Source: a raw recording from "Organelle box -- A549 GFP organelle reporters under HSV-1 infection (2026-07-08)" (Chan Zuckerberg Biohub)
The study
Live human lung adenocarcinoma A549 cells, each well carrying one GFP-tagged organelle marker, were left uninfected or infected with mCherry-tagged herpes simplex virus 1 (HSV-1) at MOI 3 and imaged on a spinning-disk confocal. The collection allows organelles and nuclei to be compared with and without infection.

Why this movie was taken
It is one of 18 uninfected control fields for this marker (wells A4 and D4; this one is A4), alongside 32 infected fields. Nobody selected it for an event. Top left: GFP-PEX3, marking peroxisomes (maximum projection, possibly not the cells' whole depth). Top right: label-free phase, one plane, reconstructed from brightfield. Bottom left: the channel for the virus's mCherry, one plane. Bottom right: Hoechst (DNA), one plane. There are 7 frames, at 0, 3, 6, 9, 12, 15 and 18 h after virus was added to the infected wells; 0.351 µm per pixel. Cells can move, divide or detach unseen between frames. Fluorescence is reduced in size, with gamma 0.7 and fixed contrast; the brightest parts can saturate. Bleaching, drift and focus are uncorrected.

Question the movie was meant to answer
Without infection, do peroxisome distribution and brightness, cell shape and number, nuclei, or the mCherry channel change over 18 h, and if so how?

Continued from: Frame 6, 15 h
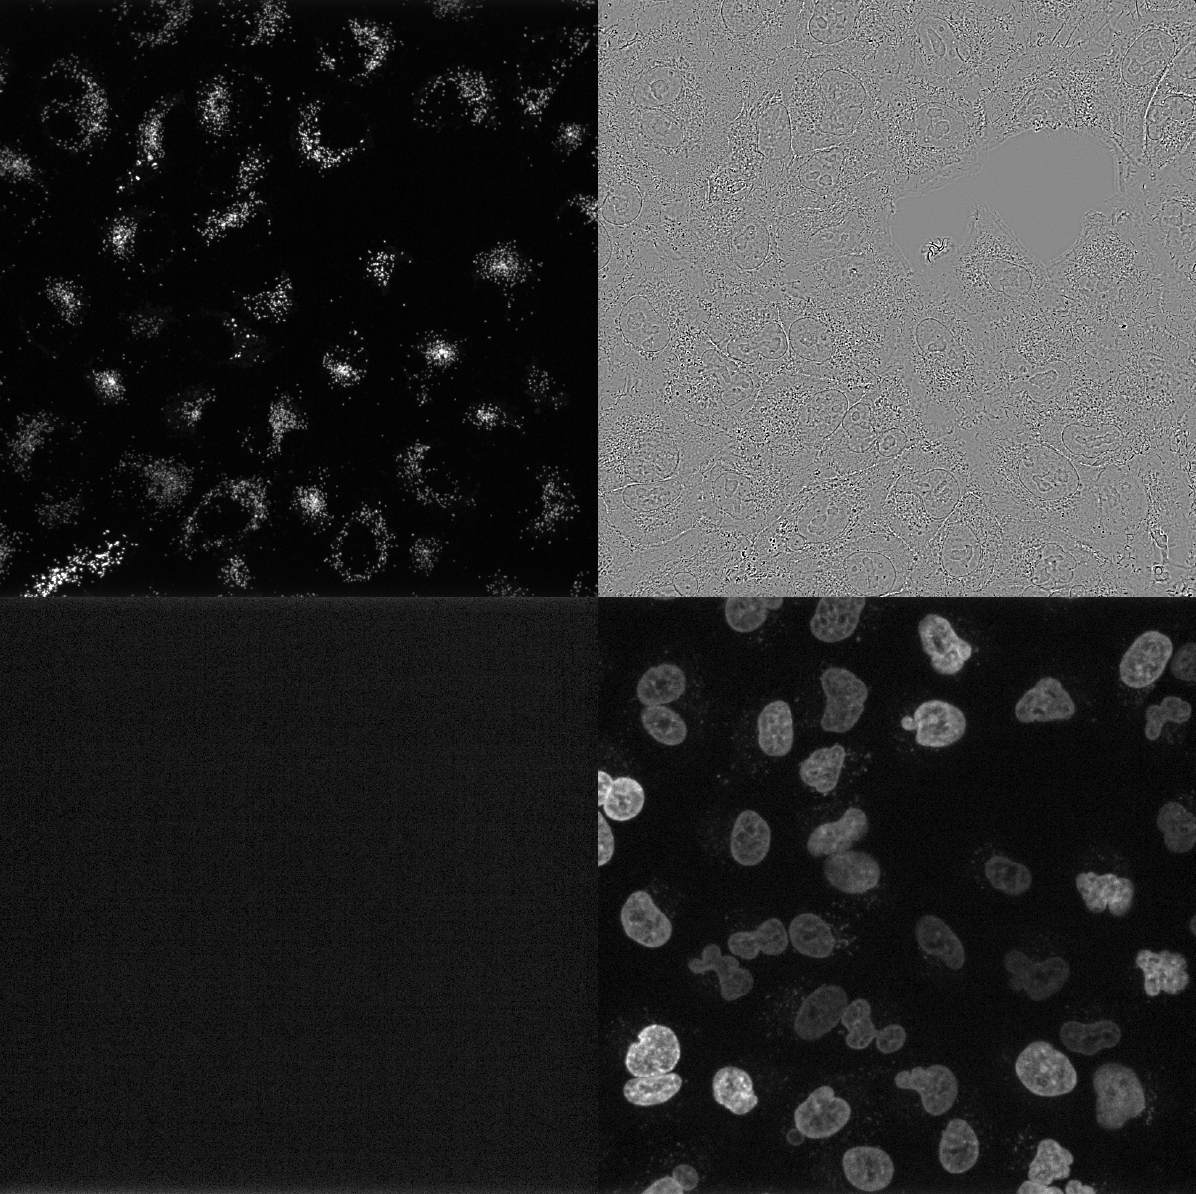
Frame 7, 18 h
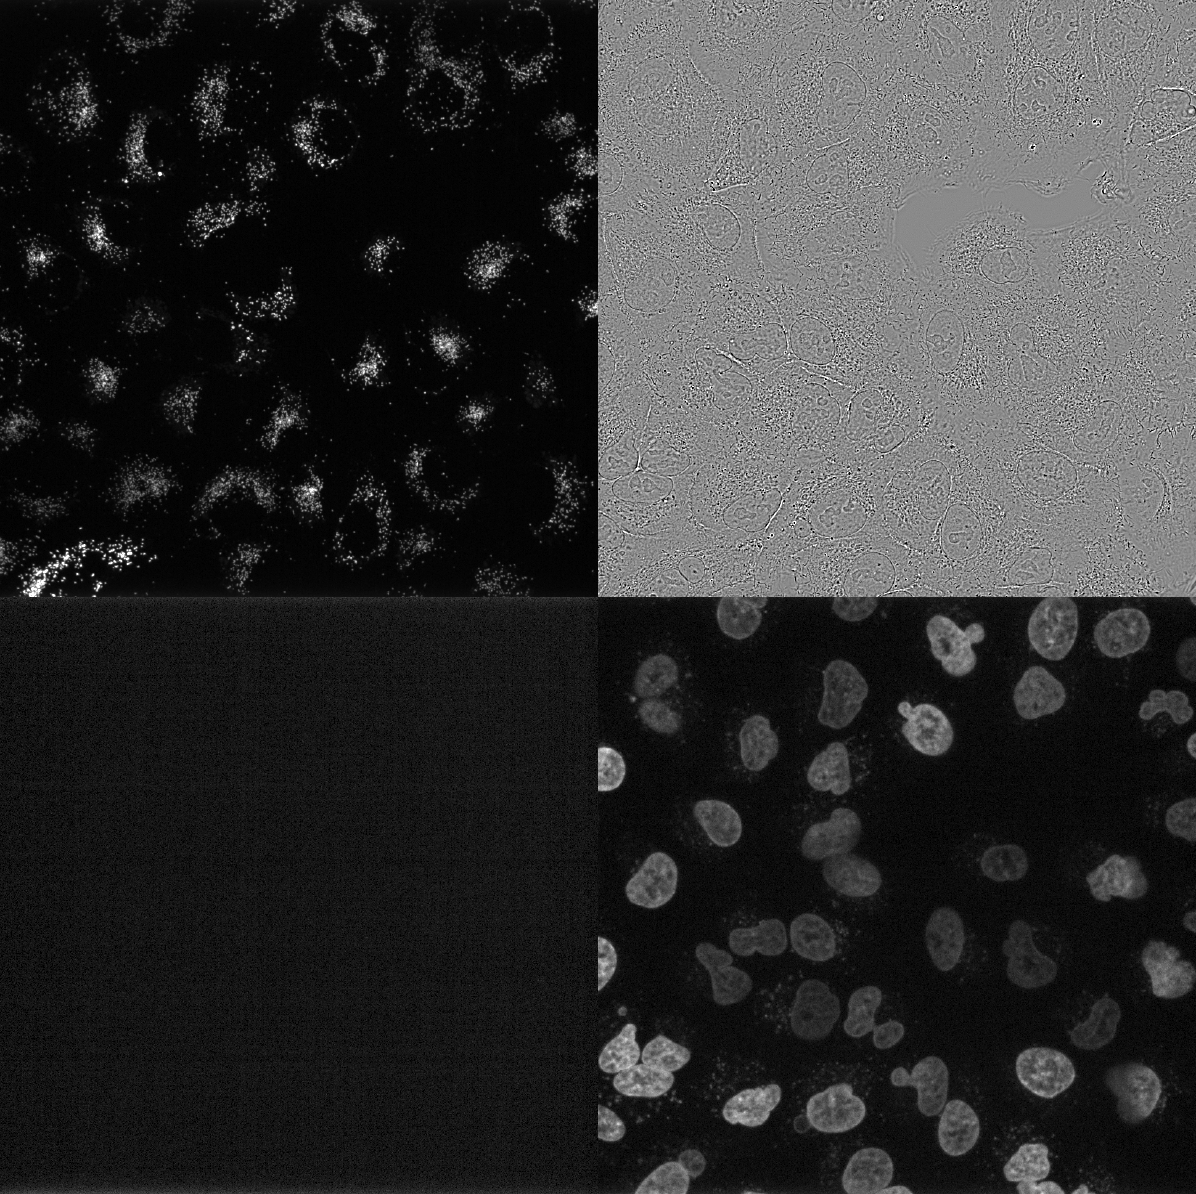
The uninfected cells kept dividing and spreading. The large upper nucleus of the bright pair at the lower left has given way to two smaller, pointed ones, and its broad peroxisome field to two clusters on outward-facing sides, fitting division with inheritance by both daughters. A small DNA body nearby may be a micronucleus.

Several lobed nuclei are now simpler, supporting post-mitotic rounding. Irregularity does not always resolve: budded nuclei persist, one knob near the top protrudes further, and the nucleus formed after the right-edge mitosis still has about four lobes. A pair of abutting nuclei near the upper left has shared one peroxisome field since 6 h without dividing, probably another binucleate cell.

Cells above the gap have advanced, leaving a narrow slit; some carry peroxisomes in open rings, perhaps because their cytoplasm is flattening. More of the bright PEX3 cell has entered, its peroxisomes curving around its nucleus, so the local brightening is still migration.

Over 18 h, peroxisomes varied with division and cell spreading, without a sustained population-wide shift in distribution or clear PEX3 induction. Total PEX3 signal rose by about a third as cells multiplied and spread, while the typical punctum dimmed by about 15%, probably through bleaching. mCherry stayed at background, giving a variable but stable baseline for HSV-1.

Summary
PEX3 marks the membranes of peroxisomes, which mostly gathered beside the nucleus, probably along microtubules focused near the centrosome. At 0 h the uninfected cells formed loose islands, with two pairs of late-mitotic chromatin masses. By 3 h those daughters had spread, one pair with lobed nuclei, and at least two more cells had probably divided. By 6 h another probable faulty division had left a multi-lobed cluster, which separated into two lobed nuclear groups by 12 h, and cells were closing the gaps.

At 9 h a binucleate cell rounded into mitosis and its peroxisomes dispersed. By 12 h two large nuclei had replaced its single chromosome mass, each with peroxisomes. Two other cells with large nuclei had also divided by then, and one at the right edge had rounded up. Further probable divisions followed by 15 h and 18 h. Clusters often lay on opposite outer sides of daughter nuclei, so both daughters usually inherited peroxisomes, though sometimes unequally. Some lobed nuclei simplified while others kept lobes or buds. By 18 h cells had reduced the open substrate from about a quarter of the field to one slit.

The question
Partly. Cells changed clearly: nuclei in view rose from roughly the low thirties at 0 h to about fifty at 18 h, through division and entry from the edges, and cells spread into the gaps. Some nuclei were lobed from the start, more became so after divisions, and several simplified by 15 to 18 h. Peroxisomes rearranged cell by cell (compact, ringed, dispersed in mitosis) without an obvious sustained population shift. PEX3 showed no clear induction: total signal rose by about a third as cells multiplied, typical puncta dimmed by about 15% (about 20% in a field of the other control well), probably through bleaching, and the brightest cell moved in from 9 h onward. mCherry stayed at background throughout, whereas it rose strongly in an infected field. Small brightness changes remain unresolved because bleaching and focus are uncorrected, and one uninfected field cannot reveal HSV-1's effect.

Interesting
1. Large nuclei preceded division better than peroxisome rings did. At 9 h, five of the six intact nuclei of about 300 µm² or more that were wholly in view divided by 18 h, against two of five interphase cells with nearly complete rings. Large nuclei probably mark G2, while rings may reflect flat, spread cells. Confidence is low to moderate, because numbers are small and the size cutoff was chosen afterwards. Test with a FUCCI reporter, tubulin label and imaging every few minutes.

2. The probable binucleate cell entered one mitosis and yielded two large nuclei (9 to 12 h). Pooling both genomes would make two mononucleate, near-doubled cells. Tetraploid cells elsewhere can divide in a pseudo-bipolar way by clustering extra centrosomes (PMC11287020). Confidence is moderate, because the division itself fell between frames. Test with H2B, centrosome and membrane labels, measuring DNA content in z-stacks.

3. Lobed or budded nuclei often followed division, and some rounded up later. Lagging chromosomes may form separate lobes that partly merge. Confidence is moderate on the link to mitosis and low on the cause, which could be A549 instability or stress from Hoechst and light; a related dye, SiR-Hoechst, causes light-dependent anaphase bridges (PMC10509460). Test with lamin and centromere labels, and unstained or less-illuminated controls.

